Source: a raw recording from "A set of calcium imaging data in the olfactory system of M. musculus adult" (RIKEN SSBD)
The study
In vivo two-photon calcium imaging of sensory neuron cell bodies, their axon terminals in glomeruli, and mitral/tufted cells, comparing activity during nasal airflow and during odors at several dilutions.

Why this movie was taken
It is one recording of many in an odor series, not chosen for what it shows. A living, tracheotomized mouse receives octylamine 1:100 (name and dilution inferred from the file label) for 12 s. Artificial sniffing is inferred, one cycle per 0.6 s. GCaMP3 (brighter when calcium rises) reports mitral/tufted cells, probably dendrites in glomeruli (inferred). Both panels show the same 326 x 24 µm strip, 0.66 µm per pixel. Top: fluorescence in gray, lightly smoothed. Bottom: dF/F against the mean of 48-53 s, 4 µm blur: black no change, red +30%, yellow +80%, white +150% or more, blue -25%, cyan -50%. There are 297 frames, 0.094 s apart, each the mean of 3 scans, covering 48.0-75.9 s of an 81 s recording. Odor onset, about 55 s, is inferred, not recorded; no breathing trace exists. Motion, bleaching and detector offset are uncorrected, and the strip is narrow.

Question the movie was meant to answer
Does mitral/tufted calcium fluorescence change around the odor period or with the sniff cycle, and if so where and when?

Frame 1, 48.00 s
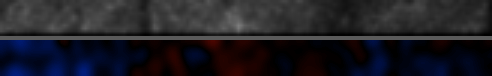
Mitral and tufted cells are the output neurons of the olfactory bulb, and most send one apical dendrite into a single glomerulus. There, axons of sensory neurons sharing one odorant receptor release glutamate onto the dendritic tuft, while periglomerular and short-axon cells shape the drive through inhibition. Depolarization opens calcium channels and NMDA receptors, so GCaMP3 reports excitation, smoothed by its slow kinetics over several hundred milliseconds. Drawing air through the nose can itself drive this circuit, because many sensory neurons are mechanosensitive as well as odor-sensitive. The experiment asks whether octylamine, an amine, adds to, reshapes or suppresses that airflow-related activity.

The strip crosses three finely mottled territories separated by darker gaps. The middle one is about 110 µm wide, and the flanks leave the field after roughly 90 µm. Mouse glomeruli have a median effective diameter near 78 µm [PMC12686850], so each territory could be one large glomerulus filled with labelled dendrites or hold more than one. About 7 s before the inferred odor onset, the tissue is near its resting calcium level: the middle territory sits slightly above its baseline mean, and one flanking territory slightly below, with weaker patches in the other. These small differences could reflect different phases of airflow-driven activity, spontaneous firing, photon noise or slight motion; one frame cannot separate them.

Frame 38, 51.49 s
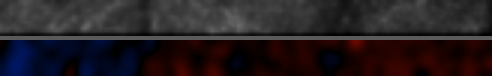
Before odor, these mitral and tufted dendrites are being driven rhythmically, most likely by the air drawn through the nose, with no sustained rise or fall. Calcium swings by about 5% of baseline roughly every 0.6 s, the inferred sniff cycle, in the middle territory (crests near 48.6, 49.1, 49.7, 50.4 and 50.9 s) and in the flank beyond the broader gap; the flank beyond the narrow gap swings more weakly. Averaged over a cycle, all three stay within about 3% of baseline. Airflow through the nose is known to excite receptor neurons to a degree that differs between glomeruli [PMC13116878].

The territories do not crest together: the middle one follows the broad-gap flank by about 0.15 s, a quarter of a cycle. A shared brightness change, or rigid tissue movement with each sniff, should make them swing together or in opposition, so separately timed input to each glomerulus fits better. Different receptor mechanosensitivity and local inhibition could set those offsets. This rhythm is the background any octylamine response must exceed or retime.

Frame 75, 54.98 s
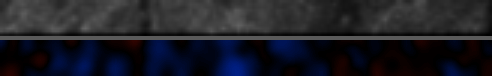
The mitral and tufted dendrites are still in their pre-odor, sniff-driven state, but the middle glomerular territory now rides on a lower calcium level. From about 52.2 s its cycle average slips from roughly 2% above baseline to 3-5% below, mainly because the troughs deepen to about -8% near 52.5 and 53.1 s while the crests still return close to baseline. Its bright focus dips most. The broad-gap flank keeps pulsing about its baseline, and its lift at 54.41 s is one crest of that rhythm; the narrow-gap flank wavers weakly about zero.

Bleaching shared by the whole strip therefore does not easily explain the middle territory's dip; weaker airflow drive, stronger local inhibition or a small focus shift could. The dip looks particular to this trial, because in three repeats of the same stimulus the territory stays level until about 55 s. No octylamine response is visible as the inferred onset arrives.

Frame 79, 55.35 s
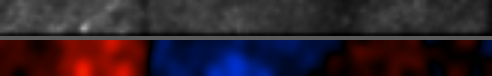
Octylamine appears to have reached the epithelium, and the three glomerular territories begin to part. The first changes are small and opposite: from 55.07 to 55.26 s the middle territory drops to about 9% below baseline, beyond its earlier drift, while the broad-gap flank lifts to about 6% before easing. Mitral and tufted dendrites of the narrow-gap flank then start a rapid calcium rise, from near zero at 55.16 s to about 20% across its inner half at 55.35 s, with foci above 30%. The foci brighten without visibly moving, and the rise stops at the gap, which favours glomerular glutamate release over motion.

Because the middle territory's new drop precedes its neighbour's visible rise, that surge cannot have started it. Less receptor input, through octylamine suppressing this receptor's basal or airflow-driven activity, or fast inhibition from glomeruli outside the strip could. The timing looks stimulus-linked, since in three repeats the same territory also falls at 55.2-55.4 s, but its earlier decline here needs a separate cause.

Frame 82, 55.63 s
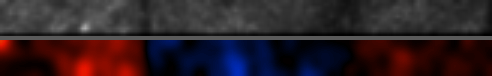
The dendrites in the responding flank glomerulus have crested and begun to ease, as expected if one inhalation delivers a brief burst of receptor input. Calcium climbs to about 45-50% above baseline at the bright focus by 55.45 s, holds near that at 55.54 s, then slips to roughly 35% by 55.63 s while the inner half stays raised. The climb took about 0.3 s; the slower easing probably reflects calcium clearance and GCaMP3 decay as glutamate release wanes, perhaps helped by periglomerular inhibition. The outer half responds only weakly and patchily. A renewed rise about 0.6 s after the first would support sniff-locking.

The middle territory does not deepen as its neighbour peaks, beyond a brief dip at 55.45 s; by 55.63 s it has eased toward baseline except at its focus. That gives little support for added lateral inhibition. The other flank fades, then lifts weakly again at 55.63 s, loosely consistent with sniff timing but still close to noise.

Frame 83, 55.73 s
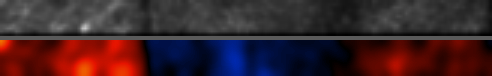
The responding glomerular territory is being driven again: its mitral and tufted dendrites regain calcium before the first rise has cleared. Within one frame the bright focus climbs from just over 30% to nearly 50% above baseline, level with its earlier peak. The inner half strengthens to about 26% on average, and the weakly responding outer half now joins in at about 15%, perhaps as more receptor axons release glutamate. The upturn starts about 0.5 s after the first climb began. Given the 0.6 s rhythm already present before odor, a second inhalation bringing more octylamine is the likely trigger, slightly early perhaps because a rising concentration brings the response threshold forward.

The broad-gap flank lifts again, to about 11% and now above its pre-odor swings, while the middle territory stays about 7% below baseline. These opposite changes argue against a shared brightness shift. Lateral inhibition could contribute to the low middle level, but it began before this neighbour's rise.

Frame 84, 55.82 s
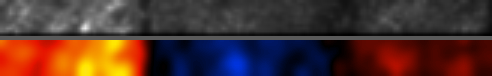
The second drive onto the responding territory is much stronger than the first, and its mitral and tufted dendrites are now excited across its whole visible width. In one frame, calcium fluorescence climbs from roughly 20-35% to 45-75% above baseline in the inner half and from about 15% to nearly 40% in the outer half. Rises this fast, in both halves at once and ending at the same gap, fit glutamate release from many receptor axons better than slow spread from the bright focus. The inner half is further ahead, as expected if its receptor axons reach threshold sooner. Octylamine may be building up in the nose, while leftover calcium and GCaMP3's steep calcium dependence could exaggerate the second step.

The middle territory barely changes, at about 8% below baseline and 15% at its focus, so any lateral inhibition of it is not graded with its neighbour's surge. The broad-gap flank holds a lift of about 12%, larger than its sniff-to-sniff swings before odor.

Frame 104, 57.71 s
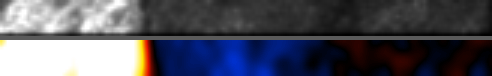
The responding territory has gone from stepwise recruitment to sustained, strong excitation. Its inner half leads, reaching half its plateau at about 55.9 s and the outer half at 56.1 s; by 56.5 s nearly all of it is past 150%, and the underlying fluorescence levels off near 200% inside and 230% outside. Sniff-linked pulses still ride on that plateau, about 25% of baseline from trough to crest, near 56.5 and 57.1 s. Repeated inhalations of octylamine probably renew glutamate release before calcium clears, and GCaMP3's slow decay fuses the bursts. Bright processes keep their places around dim, probably unlabelled, gaps, which favours a true calcium rise over motion.

The middle territory settles about 10% below baseline, only slightly lower than before its neighbour's enormous surge, so its suppression is not graded with that glomerulus's output. Reduced input to its own receptors is at least as plausible as lateral inhibition. The broad-gap flank's early lift peaks near 12% around 56.3 s and fades to almost baseline by 57.71 s, a small transient response of its own.

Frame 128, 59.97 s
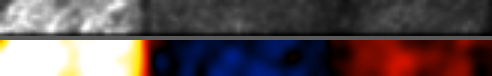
Mitral and tufted dendrites in the broad-gap flank are now being recruited a second time, slowly, after their brief early lift had faded. Calcium there sits near baseline at 57.7-58.3 s, then builds to about 15% by 59.97 s and 25% at its centre. The rise persists over several sniffs, so it is a true change of level. Gradual odor build-up, facilitating glutamate release over successive inhalations or released inhibition could cause it; slow drift remains possible.

The first responder is still strongly excited, but beneath the map's ceiling its fluorescence has begun to fall, from about 200% to 160% in the inner half and more slowly from about 225% to 195% in the outer half. Pulses about 0.6 s apart continue on that slope, so each inhalation still releases glutamate. Receptor adaptation or presynaptic inhibition could explain the decline.

The middle territory climbs from about 10% to 5% below baseline on average while pulsing with each sniff; its near return at 59.22 s is one crest. Those crests now come about 0.1 s earlier in the sniff cycle than before odor, so octylamine has changed this glomerulus's timing as well as its level.

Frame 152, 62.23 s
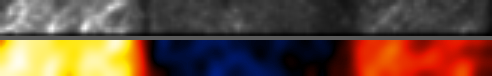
The two flanks are now moving in opposite directions: mitral and tufted dendrites in the first responder are losing calcium while those in the late responder, beyond the broad gap, keep gaining it. The first responder's inner half falls below 150% around 61.10 s, the outer half follows, and by 62.23 s most of it sits at roughly 70-135%. If the inferred 12 s odor period is right, octylamine is still present. Receptor adaptation is a strong candidate, since in other work habituation of bulb responses was mostly peripheral [PMC4585128]; presynaptic inhibition or synaptic depression could add to it.

Each sniff still produces a pulse, but the halves are not synchronous: outer crests near 60.2, 60.7, 61.4 and 62.0 s precede the inner ones by about 0.1-0.2 s. That suggests two sets of receptor axons rather than one shared input.

The late responder reaches about 33% on average, with elongated processes brightening in place. Its wavering is the sniff rhythm riding on slow recruitment. Opposite trends argue against shared bleaching or scattered light. The middle territory stays about 5% below baseline and follows neither neighbour, so graded lateral inhibition remains unsupported.

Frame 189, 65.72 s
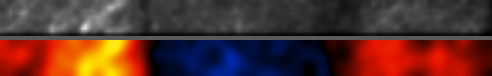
The first responder's mitral and tufted dendrites are losing excitation unevenly, while the late responder has stopped gaining. The outer half falls fastest, from roughly 130% above baseline to about 30% by 65.25 s; the inner half averages near 80% until 64.6 s, with patches near 100%, then eases to about 50-65%. This decline over seconds outlasts GCaMP3's usual decay of several hundred milliseconds, so synaptic drive is probably waning before the inferred odor end near 67 s.

Their sniff pulses also differ in timing: inner crests at 62.8, 63.4, 64.0 and 64.6 s trail the outer ones by about 0.2-0.3 s, and the shift occurs abruptly about 55-60 µm inside the gap. With different decay and timing, the two halves look like two neighbouring glomeruli, or two separately driven compartments. Weak input cannot explain the outer half's earlier fade, because its plateau was at least as high; faster adaptation or stronger presynaptic inhibition could.

The late responder peaks near 36% at 64.02 s, then slips to about 24%. The middle territory stays about 5-6% below baseline, lower at its focus, and does not rebound as its strong neighbour weakens.

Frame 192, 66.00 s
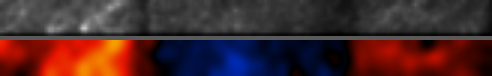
Mitral and tufted dendrites in both flanks are now losing calcium together, on the falling limb of a sniff cycle. In about 0.3 s the first responder's inner half drops from about 61% to 41% above baseline on average, and its outer half weakens slightly. The late responder falls from about 24% to 14%, mostly after 65.91 s. The inner half crested near 65.2 s and again at 65.7-65.8 s, so this is the expected trough between inhalations: glutamate release pauses, calcium clears and GCaMP3 decays. The fall is superimposed on the slower loss of drive, from adaptation or fading octylamine, that was already under way.

The middle territory shows its own small crest at 65.81 s, about 3% below baseline, then returns to about 6% below, deeper at its focus. All three territories dim in the last frame, but the same alternation has repeated every 0.6 s, so a chance focus shift is not needed to explain it.

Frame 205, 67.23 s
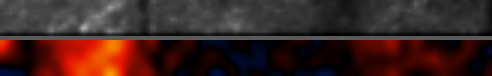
The mitral and tufted dendrites of the first responder are still being re-excited by each sniff as their overall drive wanes. Their inner half bottoms near 34% at 66.19 s, rebounds to about 44% at 66.38 s, sinks to 26% at 66.66 s, climbs to about 52% at 67.04 s with patches near 75%, then eases again. These crests continue the roughly 0.6 s series seen since before odor, so inhalation-timed glutamate release is the best reading even without a breathing trace. The outer half fades to about 10%, and its last weak crest at about 66.9 s again precedes the inner one, which a shared focus shift would not produce.

The late responder follows the first rebound weakly, near 16%, then drops to about 8%, as expected if its drive is failing.

The middle territory stays about 6-8% low until 66.85 s, then rises to baseline by 67.23 s, some 12 s after its drop began. Release from octylamine's suppression, with airflow drive recovering, would fit the inferred odor end; earlier crests never lifted the whole territory this far.

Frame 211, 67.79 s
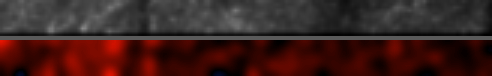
The first responder's mitral and tufted dendrites are losing their odor-period excitation, and the next sniff pulse nearly fails. Calcium in the inner half falls from about 36% above baseline to about 15%, interrupted only by a plateau near 20% at 67.5-67.6 s, where the next crest was due. If artificial sniffing continued, as the rhythm elsewhere suggests, octylamine had supplied most of the drive behind the larger pulses, and airflow alone adds little while the receptors are still adapted. The speed fits calcium clearance and GCaMP3 decay after glutamate release drops, close to the inferred odor end.

The middle territory's recovery persists: it passes baseline and reaches about 7% above it by 67.79 s, its focus recovering last. Release from suppression together with returning airflow drive could cause this. The same crossing above baseline at about 67 s occurs in three repeats of the stimulus, which ties it to odor ending rather than chance focus drift. The late responder, holding near 6-9%, and the first responder's fall argue against a uniform brightness shift.

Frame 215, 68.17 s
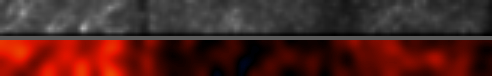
The mitral and tufted dendrites of the first responder are being driven again, and the outer half, which had faded to about 8%, now joins fully. Calcium bottoms out at 67.9-68.0 s, then climbs over about 0.2-0.3 s to roughly 25% above baseline in both halves, with foci near 40%. The upturn comes when the next sniff crest is due, after one very weak pulse. Its input could be residual octylamine or returning airflow drive, with receptors recovering from adaptation or presynaptic inhibition; a post-odor rebound is also possible. The same turn-around at 68.0-68.3 s appears in three repeats of the stimulus, so it belongs to the response rather than to chance firing.

The late responder also lifts, to about 13%. The middle territory eases from about 8% to 4% above baseline, its normal sniff trough, and stays above the odor-period level. These opposite movements fit the territories' different sniff phases and argue against a uniform brightness shift; they do not require renewed lateral inhibition.

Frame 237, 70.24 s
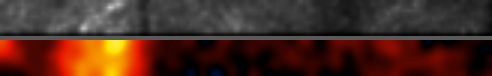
Mitral and tufted dendrites in the inner half of the first responder are strongly re-excited after the inferred odor end, in sniff-timed pulses that grow: about 29% above baseline at 68.27 s, 53% at 68.83 s and 80% at both 69.40 and 70.06 s, with patches above 120%. The outer half pulses on the same sniffs but stays weaker, near 25-35% at its crests, and at 70.24 s it is simply in a trough. Growth in one half without the other fits two glomeruli, or two separately driven compartments, recovering differently.

Receptors recovering from adaptation while octylamine still lingers could make each inhalation more effective than the last; a post-odor circuit rebound is the alternative. The same re-excitation peaks at 69.6-70.8 s in three repeats, so it is a reproducible part of the response.

The late responder joins weakly, near 15% at each crest. The middle territory swings between about -1% and +8%, cresting roughly 0.2 s after its neighbour's pulses, and averages slightly above baseline. Its dips as the inner half surges therefore reflect its sniff phase, not necessarily lateral inhibition.

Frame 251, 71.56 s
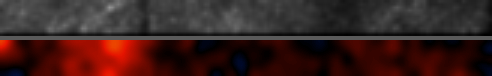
The mitral and tufted dendrites of the first responder are losing their late excitation pulse by pulse, as expected if successive inhalations release less glutamate. Inner-half crests fall from about 56% above baseline at 70.62 s to 45% at 71.19 s, and the troughs from 45% at 70.34 s to 28% at 71.00 s and 25% by 71.56 s. Crests 0.57 s apart keep the sniff rhythm. Clearing octylamine or a fading post-odor rebound could explain the decline.

The outer half follows the same sniffs at about 15-25%, with shallower pulses than the inner half and a slow fall of its own. Unlike in the odor period, its timing now nearly matches the inner half's, so the two sets of axons are again excited almost together.

The late responder pulses to about 15% twice, then slips to about 6%. The middle territory hovers 2-3% above baseline with its own small rhythm and shows no lasting change as its neighbour weakens, so graded lateral inhibition remains unsupported.

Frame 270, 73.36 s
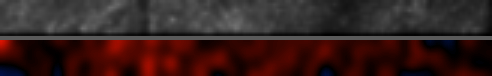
The mitral and tufted dendrites of the first responder are still driven on every sniff, but each pulse is weaker and the excitation is running out. Calcium in the inner half crests at about 42% above baseline near 71.8 s (focus near 70%), 37% at 72.41 s and 20% at 73.0 s, then sinks to about 10% by 73.36 s. The regular 0.6 s spacing continues the series, so inhalations are probably releasing less glutamate each time as residual octylamine clears or a rebound fades. The outer half follows with only faint pulses, mostly below 10%; its far edge remains brighter.

The middle territory pulses too, cresting about 0.25 s after its neighbour at 72.0, 72.7 and 73.3 s, the last reaching about 10% above baseline. Its dip during the neighbour's pulse at 71.85 s is therefore part of its own sniff cycle and needs no lateral inhibition, and its growing crests suggest airflow drive regaining strength. The late responder wavers between about 4% and 9%, with no matching rise at 73.3 s, so a shared brightness shift explains the middle territory's crest poorly.

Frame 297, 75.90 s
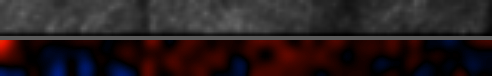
The first responder's mitral and tufted dendrites have run down to rest: the late excitation, which outlasted the inferred odor end by several seconds, is over. Their inner half gives one last weak pulse, about 16% above baseline at 73.64 s, and then declines to zero by 75 s without another clear one, as expected once receptor axons stop releasing extra glutamate. Small patches sit about 5-10% below baseline, perhaps from bleaching or slight drift. The late responder also returns to baseline.

The middle territory keeps pulsing about every 0.6 s, with crests of 6% near 73.8 and 74.4 s and 10-12% near 75.1 and 75.7 s and returns almost to baseline between them. This looks like airflow drive, restored and at least as strong as before odor, acting on a glomerulus that octylamine had held low. The persistence of this rhythm also indicates that sniffing continued while the neighbours fell silent. Rising crests argue against uniform bleaching.

The first responder's far edge stays about 30% up beside a dimmed patch. That pairing suggests a small tissue shift, so this edge is poor evidence of separate activity.

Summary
Mitral and tufted cell dendrites receive glutamate from receptor axons within glomeruli, while local interneurons restrain that drive; GCaMP3 reports the resulting calcium slowly. The strip crosses three territories. Before odor all three pulse weakly every 0.6 s, the inferred sniff cycle, each with its own phase. At about 55.1-55.3 s they diverge. The middle territory drops, settling about 10% below baseline. One flank fires two steps (55.3 and 55.8 s), exceeds 150% by 56.5 s and plateaus near 200-230%, with sniff pulses riding on top. It declines from about 59 s, inner half first, probably through receptor adaptation or presynaptic inhibition. The other flank gives a 12% transient at 56 s, then rises slowly from 58-59 s to about 36% near 64 s and fades. Near 67 s the middle territory recovers to slightly above baseline and keeps pulsing to the end. The first responder falls to about 12-15% near 68 s, is re-excited in growing sniff pulses to about 80% in its inner half at 69.4-70.1 s, and fades to rest by 75 s.

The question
Yes, for both parts, with limits. Around the odor period, the first responder's rise far exceeds earlier fluctuation (48.00 versus 55.73 and 62.23 s), the late responder rises more weakly (62.23 s), and the middle territory falls and recovers. All three patterns recur in three repeats of the stimulus. The middle's small drift from 52 s does not recur and is particular to this trial. With the sniff cycle, calcium oscillates at about 1.66 per second before, during and after odor in every territory. Phases differ between territories: before odor the middle crests about 0.15 s after the late responder. During odor its crest comes 0.1-0.2 s earlier in the cycle, in all four trials, so octylamine alters timing as well as level. Scattered light or rigid motion cannot easily produce different phases, although focus changes cannot be measured here. No breathing trace, odor-onset record or airflow-only control is available, so locking to inhalation itself and the airflow contribution remain inferred.

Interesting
1. The first responder was re-excited after the inferred odor end (68.17-70.24 s), in growing sniff pulses that recur in every repeat. Residual octylamine acting on receptors recovering from adaptation, or a circuit rebound, could explain it. I am confident of the event, not of its cause. Record odor with a photoionization detector and image receptor axon terminals alongside the dendrites.

2. The first responder probably contains two glomeruli or separately driven compartments. During odor the inner half's sniff pulses trail the outer half's by about 0.1 s on average, in all four trials, with an abrupt step in phase between them (62.23-65.72 s), and the halves decay differently. I am fairly sure of two inputs. A wider field with labelled glomerular borders would settle it.

3. The middle territory was suppressed during odor, and its focus, dimmed at 55.73 s, was brighter again by 75.90 s. The drop precedes the neighbour's surge and does not scale with it, so lateral inhibition from that neighbour is unlikely to be the trigger. Reduced receptor input is plausible; in other work suppressed mitral/tufted calcium nearly always accompanied suppressed glutamate input [PMC8059884]. I am fairly confident of odor-linked suppression and unsure of its mechanism. Image glutamate there, with airflow stopped or delivered without odor.

